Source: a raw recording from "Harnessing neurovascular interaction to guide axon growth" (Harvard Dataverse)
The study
The authors grow microvessels from human brain endothelial cells (hCMEC/D3) and brain vascular pericytes in a collagen/hyaluronan gel inside a microfluidic device, and test their barrier and their use for guiding axons. No neurons or axons are described in this assay.

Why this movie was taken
It is one of many recordings of the barrier assay, made at several stage positions per device, with or without thrombin, to measure vessel permeability. 4-kDa FITC-dextran is perfused through the gel, outside the vessels. This sample is read from its file name as grown without flow; no thrombin is named. Day 5 per the paper; pump rate and perfusion onset are unrecorded. Grey is 488 nm fluorescence, which combines GFP (pericytes, bright cells) and dextran (diffuse); endothelial cells are unlabelled, and structures that exclude dye would look dark. Single confocal plane, 59 frames, 61.1 s apart, 0 to 59.0 min; 0.82 µm per pixel, field about 630 µm wide. Contrast is fixed (gamma 0.7). Frames are smoothed, shrunk and not registered, so drift can move cells or take them out of the plane. The view changes abruptly at frame 29, an inferred sample or focus shift. The field need not contain a lumen.

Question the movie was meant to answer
How does dextran fluorescence in the gel, and inside any vessel lumen, behave over the recording?

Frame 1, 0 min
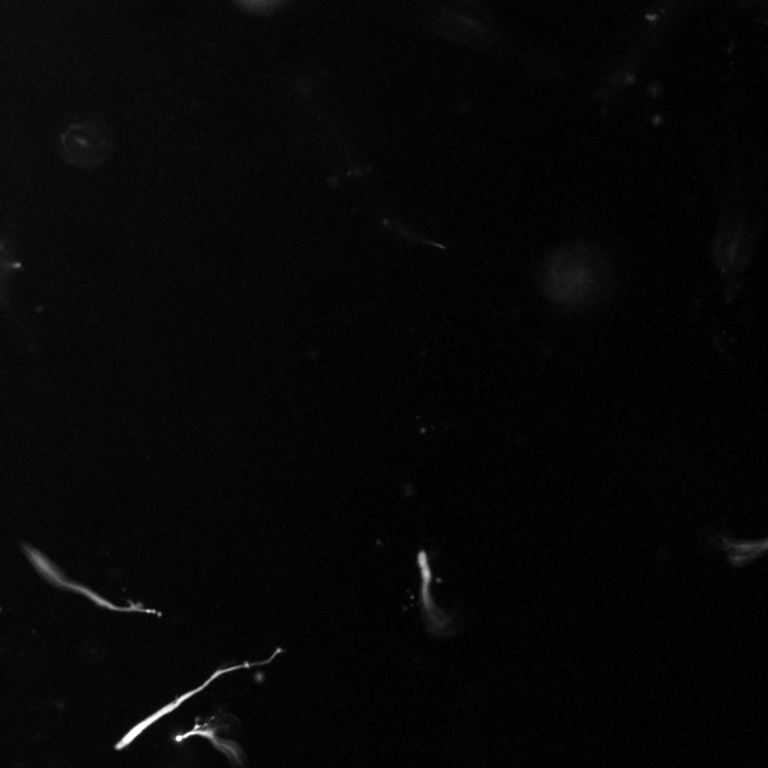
This gel holds an engineered piece of brain microvasculature: human endothelial cells that can assemble into tubes sealed by tight junctions, and pericytes that, in brain capillaries, lie along the endothelium and help stabilise its barrier. The collagen/hyaluronan matrix around them is mostly water, so 4-kDa dextran should spread through it readily, by diffusion over tens of minutes across a field this wide, or faster if perfusion drives flow. A sealed endothelium should slow its entry, leaving a lumen darker than the gel, while a leaky one would let the lumen fill. The assay thus probes leakage from the gel inward.

At the start, little or no dextran has reached this plane, because the matrix between cells is nearly black. The GFP-expressing pericytes therefore supply almost all the signal. Several are spindle-shaped, and the longest stretches roughly 160 µm, tapering into a thin, kinked process, as expected of cells gripping a fibrous matrix; others show only a blurred body or a tip because they cross the focal plane. The few rounded cells may be poorly spread or out of focus. Whether any pericyte lies on a vessel cannot be told: the endothelium is unlabelled, and an empty lumen cannot stand out until dye fills the surrounding gel.

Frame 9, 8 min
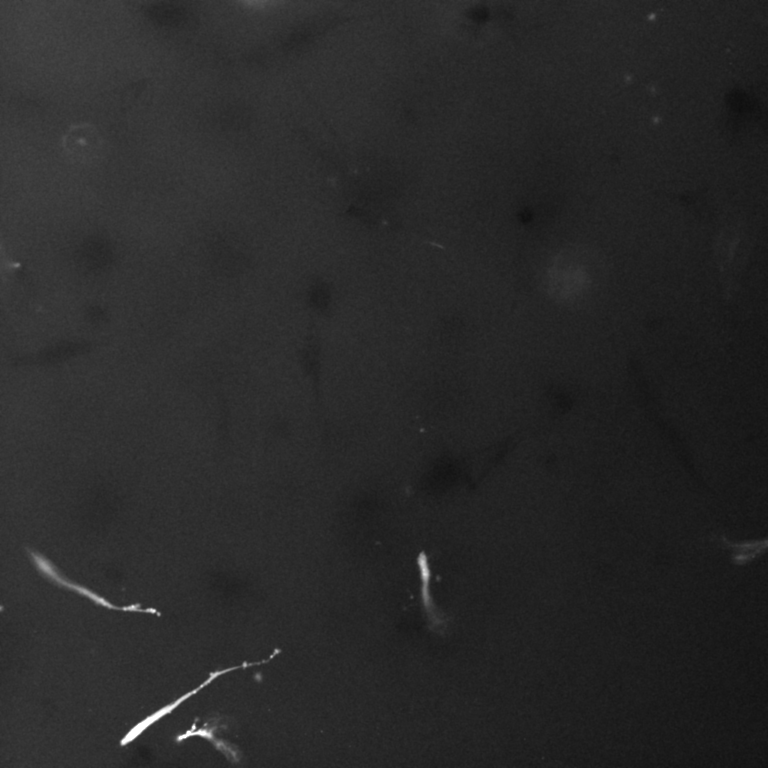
Dextran has now reached this plane and is spreading between the cells. The gel is still almost dark at 1 min, brightens by about 3 min and then fills at a steady rate. It stays brighter toward the upper left than along the right side, so dye probably arrives from the upper left, although uneven illumination could add to this gradient. In other work 4-kDa FITC-dextran diffuses at about 135 µm²/s in solution and only slightly slower in cell-free collagen gel (PMC3842966), enough to cross this field in roughly 25 min; slow perfusion also remains possible.

The filling gel exposes what excludes dye: blurred, roughly rounded shadows and a few dark streaks, one about 120 µm long and only some 10–15 µm wide. Intact plasma membranes keep dextran out over minutes, so these are probably unlabelled endothelial cells or thin cords. A narrow sealed tube would look similar, and no clear wall-bounded lumen is visible, so barrier function cannot be judged yet.

The long pericyte is shortening. Its thick end draws in about 5 µm along its own axis and its far tip about 2 µm, while a nearby spot holds still, and from about 3 min its smooth thin process becomes a row of beads. The short pericyte beside it raises rounded bulges that come and go. Tilt alone would not bead a process that stays sharp, so this is probably true retraction with blebbing, but nothing here reports the trigger.

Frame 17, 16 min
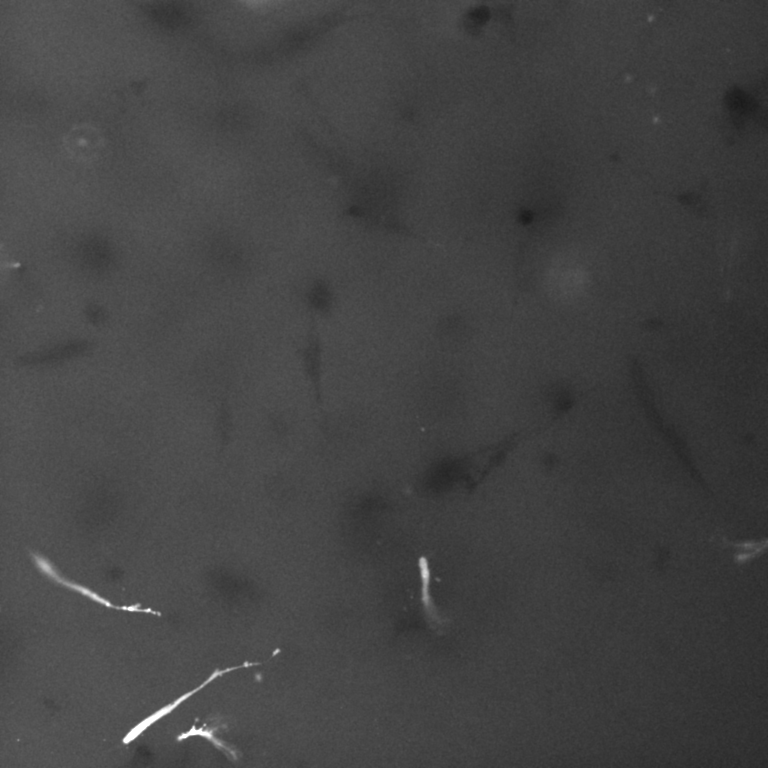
Dextran keeps loading the matrix, with no plateau yet: the gel between cells roughly doubles in brightness from 8 to 16 min, at the same rate as before. The right side gains dye too but remains dimmer. The lower left gains fastest and draws level with the upper left, so supply now seems to come from the left side as a whole. This gradual filling suits a small dextran diffusing through a watery gel, though slow perfusion could look similar.

The unlabelled cells now stand out because their membranes keep excluding dye as the gel around them fills. One is a spindle with tapering ends; another has a broad body with angular arms, one reaching toward a neighbouring shadow. These look more like spread, probably endothelial, cells or early cords than open vessels. The shadows lighten only in proportion to the gel, the spindle staying near 73% of its surroundings, as expected of dye above and below a cell rather than dye leaking in. No clear lumen can be compared with the gel.

The long pericyte goes on retracting: its thick end recedes another 2–3 µm, and between about 10 and 14 min the beaded process thins until a bright bulb at its tip looks detached. A thread too faint to see could still join them. The central cell's upper tip recedes too, by about 4 µm. Retraction or local pinching of the process explains this better than tilt alone, since the beads and bulb stay sharp.

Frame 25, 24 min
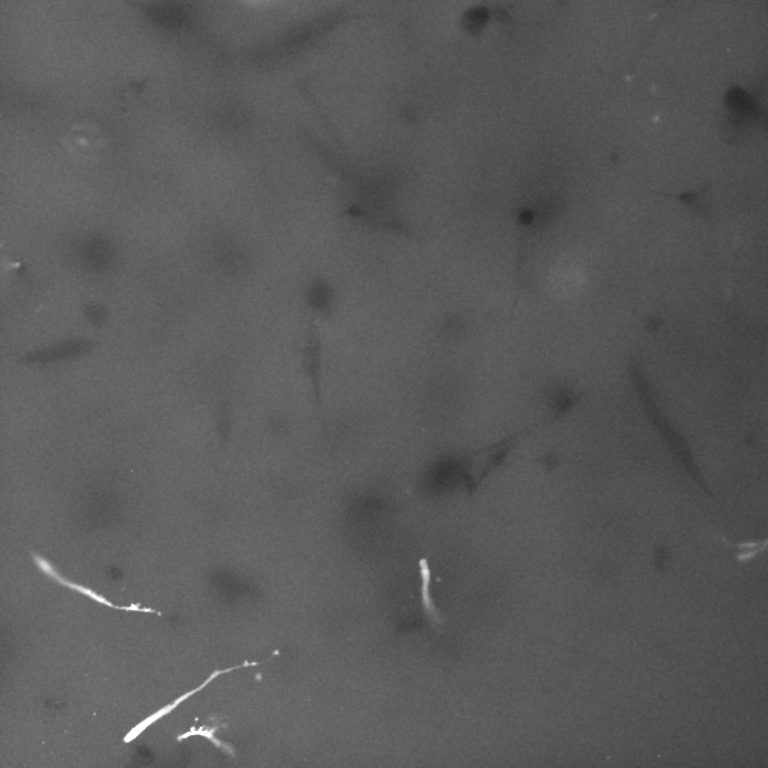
Dextran is still loading the matrix without a plateau, brightening the gel by about half from 16 to 24 min at an unchanged rate. The dimmer right and lower-right gel gains about as fast as the left, rising from roughly 60% to 70% of the left's level. The difference across the field is therefore shrinking only in proportion, not in absolute size, so a gradient that can keep driving tracer across remains. A small tracer fed from the left would do this, and slow perfusion remains possible.

The unlabelled cells still exclude dye, so the brighter gel outlines them more sharply. The broad, angular cell's arm can now be followed as a fine strand almost to its neighbour. Because the strand was already faintly present and does not visibly advance, it was probably revealed by dye rather than newly grown. It could be an early endothelial connection, but contact is unproven. The long spindle to the right remains dark along its length, consistent with an intact cell or thin cord; a narrow sealed tube is not excluded, but no lumen can be resolved to test the barrier.

The pericytes' retraction slows without reversing. The long cell's thick end recedes only about 1 µm more, about 8 µm in all since the start, and the isolated tip bulb and beaded remnant persist. The short cell beside it still changes its rounded bulges, so it remains active rather than inert.

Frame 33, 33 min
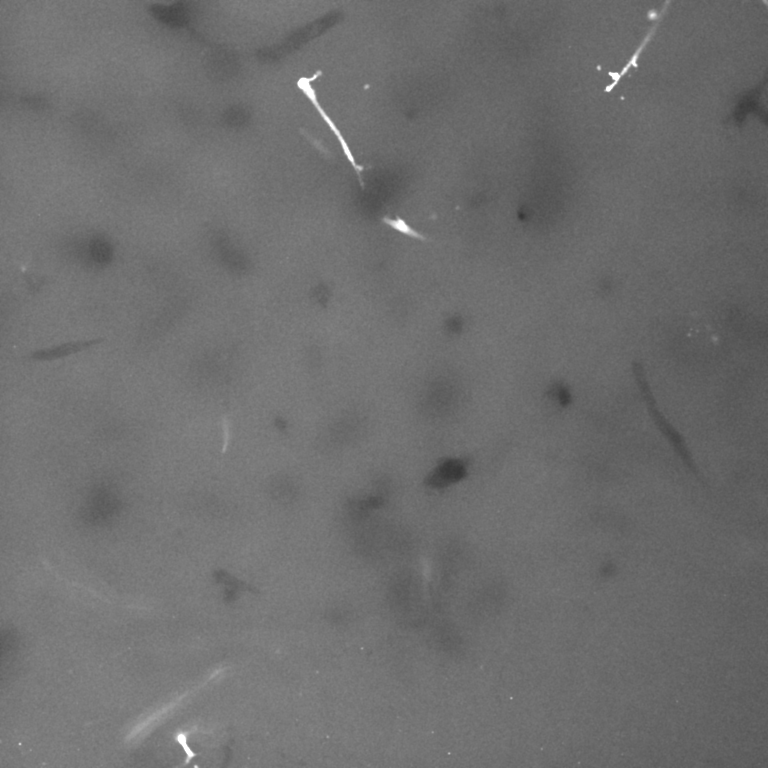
The cells are not suddenly rearranging. Between 27 and 28 min the focus jumps to another depth at the same site, because the dark spindle and the angular cell's body keep their positions while the earlier pericytes blur and others appear sharp within one frame. The new plane shows pericytes spread through the gel's depth. The angular cell's strand has left focus, so its loss is not evidence of retraction.

Dextran still seems to be loading: the gel brightens slightly before the jump and again from 28 to 33 min, with the right still a little dimmer. The step between planes cannot be read as influx. The spindle stays dark in this plane too, but no lumen is resolved.

Two faint bright streaks emerge by 32–33 min near earlier shadows, and a sharp pericyte also overlaps one, so I was too quick to call the dark shapes mainly endothelial: some may be out-of-focus pericytes. Slow focal drift probably reveals the streaks, though dye uptake by damaged cells is possible.

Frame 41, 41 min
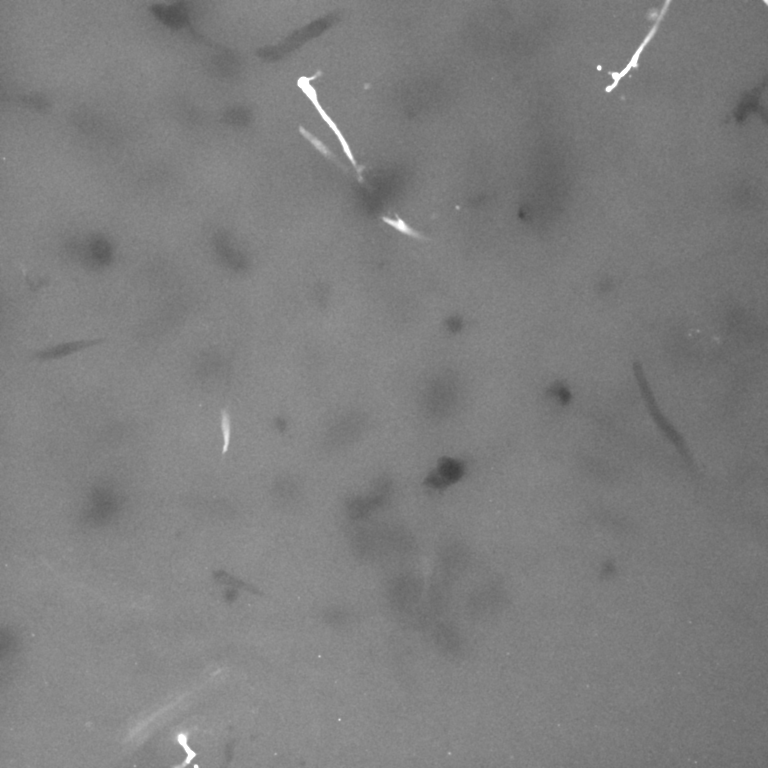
Dextran continues to accumulate in the matrix: the gel brightens gradually across the whole field from 33 to 41 min, without a clear plateau, and its right side remains slightly dimmer. Continued supply from outside the field probably drives this, although a slow change in focal depth could contribute.

The two streaks noted earlier, beside the long pericyte and at mid-left, brighten and sharpen, while the broad streak at lower left and the one among the central shadows fade. These opposite changes favour pericytes passing into and out of focus, and weaken the idea of dye entering damaged cells. The long pericyte's fainter lower tip is therefore poor evidence of retraction.

The dark spindle and angular cell still exclude dye, as intact membranes should. The lower-central shadows stand out more clearly as a branching group about 140 µm across, possibly clustered cells or an early cord. Without a resolved wall and lumen, their darkness does not demonstrate a sealed vessel.

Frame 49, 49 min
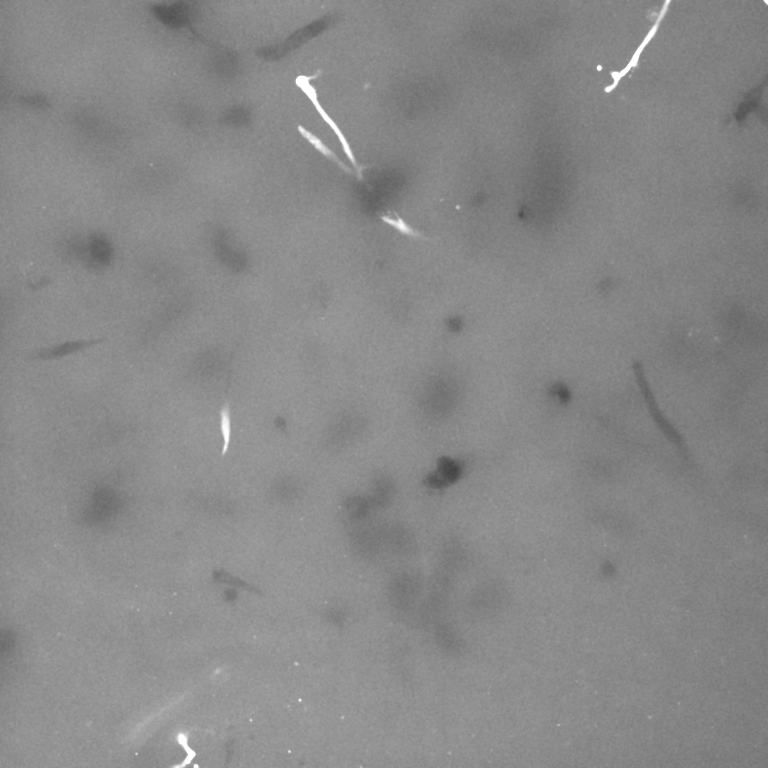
Dextran is still accumulating in the matrix, now more slowly: the gel brightens by about 12% between 41 and 49 min, at roughly two thirds of its rate over the previous eight minutes, and its right side remains about a tenth dimmer. The slowing fits a tracer whose gradient is running down, but the gel is still filling, so it has not reached balance with its supply; slow focal drift could contribute a little.

The unlabelled cells still exclude dye, consistent with intact membranes. The top of the lower-central group now resolves into adjoining rounded lobes, as does the compact dark body above it. This favours clustered cells over one continuous tube and weakens my suggestion of an early cord. No wall-bounded lumen appears, so barrier function remains untested here.

The pericyte beside the long one gains signal along its length and can be followed nearly to the long cell's lower end, while the broad lower-left streak fades further. These opposite changes again suggest focal drift rather than growth or new GFP, and contact between the two cells is unproven. The long pericyte holds its shape.

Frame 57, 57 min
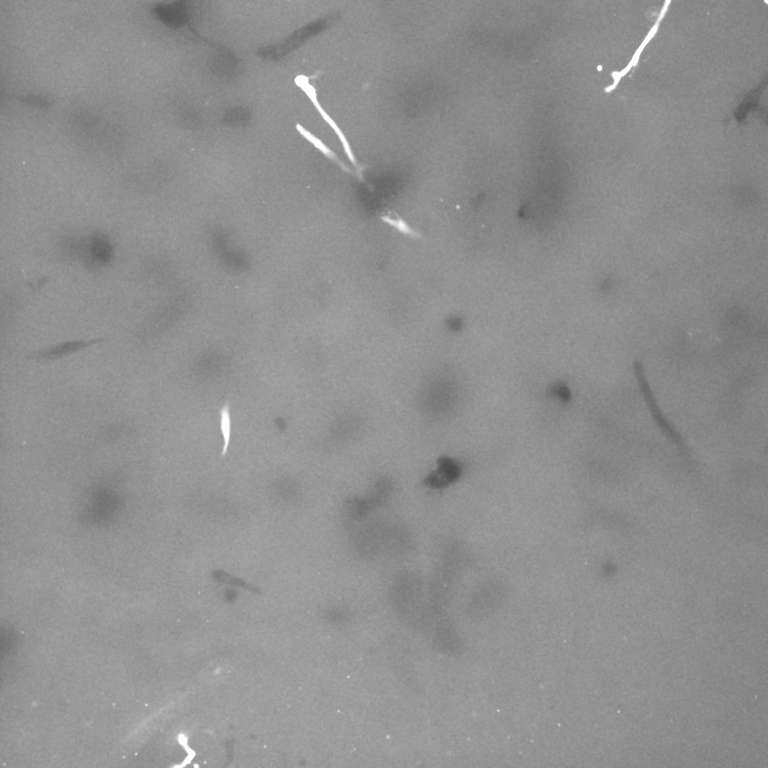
Dextran is still loading the matrix, though ever more slowly: the gel brightens by a further 7% or so from 49 to 57 min, with all parts of the field gaining together, and the right side remains about a tenth dimmer. Focal drift could contribute but would not readily produce so even a rise. Across the recording the gel fills at a nearly constant rate through the first half hour and slows clearly only after about 40 min, as expected when a small tracer's concentration gradient runs down. It has not levelled off, and the focus jump prevents fitting one continuous curve.

The unlabelled cells still exclude dye. The long spindle, the lobed central body and the lower-central group keep their shapes and their darkness relative to the gel, consistent with intact membranes and no obvious loss of cell integrity. Because no wall-bounded lumen has been resolved, this field reports gel loading and cell exclusion, not vessel permeability.

The pericyte beside the long cell sharpens and brightens further, whereas the short one beyond the large shadow blurs slightly and the lower-left streak fades. Continued focal drift explains this better than movement or altered GFP expression.

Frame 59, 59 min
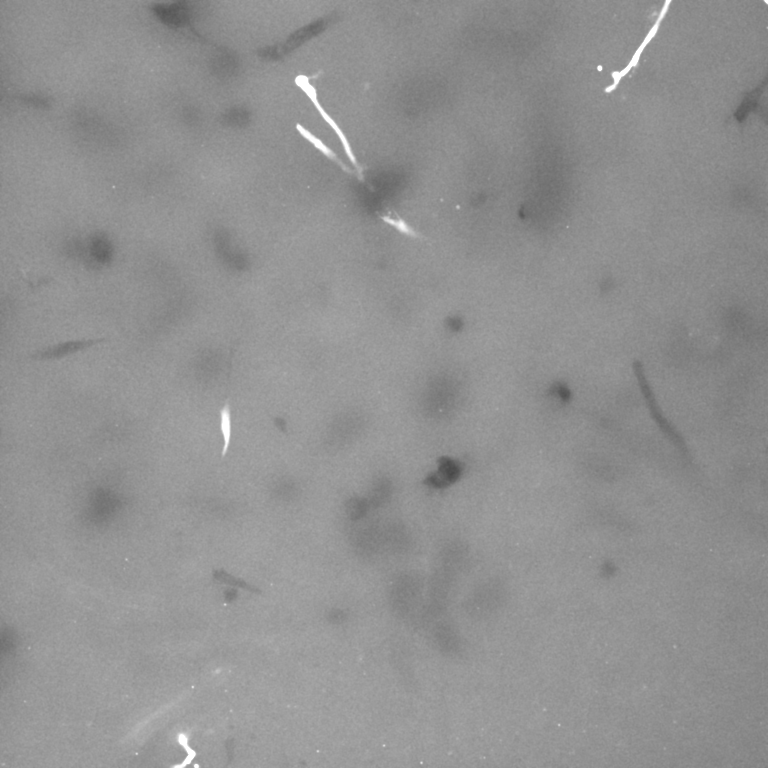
The cells do not visibly change over these last two minutes, but the matrix is still taking up dextran: the gel brightens by about another 2%, the same slow pace as in the preceding eight minutes. The tracer is therefore still short of balance with its supply when the recording ends. The unlabelled cells still exclude the dye: the spindle, the lobed central body and the lower-central group stay dark with the same outlines, and the pericytes keep their length and position.

Over the hour, a small dextran filled this watery gel steadily and then more slowly, as its gradient ran down, while cell membranes kept it out. The field therefore answers the gel half of the question, except for the final level. It leaves the lumen half open, because no wall-bounded lumen was resolved in either focal plane. The persistent dark shapes show that cells exclude dextran, not that an endothelial barrier is tight, and a vessel permeability should not be calculated from them.

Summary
This gel models brain microvasculature: endothelial cells can assemble into sealed tubes, pericytes support them, and dextran in the matrix tests whether an endothelium blocks its entry. At 0 min the matrix holds almost no tracer, so GFP-expressing pericytes dominate. Dextran reaches the plane by about 3 min, probably from the left or upper left, and fills the gel at a nearly constant rate through 27 min. Diffusion through the watery matrix would suffice, though slow perfusion may help. Unlabelled cells appear as dark spindles, rounded bodies and a lower-central cluster because their membranes exclude dye; some may be out-of-focus pericytes. Meanwhile the long pericyte shortens and its thin process beads.

At about 28 min focus jumps to another depth at the same site, revealing different pericytes. In this plane the gel brightens to the end, ever more slowly after about 40 min, and has not levelled off at 59 min. The cells keep excluding dye. Later appearances and disappearances of pericytes mainly reflect focal drift.

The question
This movie answers the question partly. Gel fluorescence rises from near black at 0 min at a constant rate from about 3 to 27 min. In the second plane it gains about 21% from 33 to 41 min, 12% from 41 to 49 min, 7% from 49 to 57 min and 2% in the last two minutes, so it is slowing but has no plateau. The right side lags throughout: the left-to-right difference persists to about 35 min and then eases, leaving the right roughly a tenth dimmer, partly perhaps from illumination. The focus jump prevents joining the two planes into one uptake curve. Lumen behaviour is not answered: no wall-bounded lumen is resolved in either plane. The dark shapes at 16, 33, 49 and 59 min keep a nearly constant darkness relative to the gel, which shows dye exclusion by cells or possible thin cords, not a tight barrier, so vessel permeability cannot be calculated here.

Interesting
First, the long lower pericyte retracts as dye arrives. Its thick end recedes about 8 µm between 0 and 24 min, fastest in the first 8 min; its thin process beads from about 3 min, and by 14 min the tip bulb looks detached. Two neighbours also recede by several micrometres. I am fairly confident of the beading and shortening in the long cell, less so in the others, where focus may contribute. The cause is unknown: dye arrival, handling, light and ordinary motility are all possible. Cultured human brain pericytes retract within 20 min of simulated ischaemia (PMC12202568), so stress is one candidate. Registered z-stacks with dye-free perfusion and lower light would test this.

Second, two elongated pericytes converge on a large dye-excluding shadow, and a third lies at its other side (33–59 min). This could be pericyte recruitment to endothelial cells. I am sure of the projected arrangement, but not of contact or cell identity. CD31 staining, pericyte labelling and three-dimensional imaging would resolve it.

Third, the compact dark body looks smoother at 33 min, notched by 41 min and distinctly lobed by 49 min, while staying equally dark relative to the gel, so it is not visibly taking up dye. It may be a cell cluster, or a cell blebbing under stress. Confidence is low because focus drifts. Nuclear, membrane and viability dyes in z-stacks would separate these.

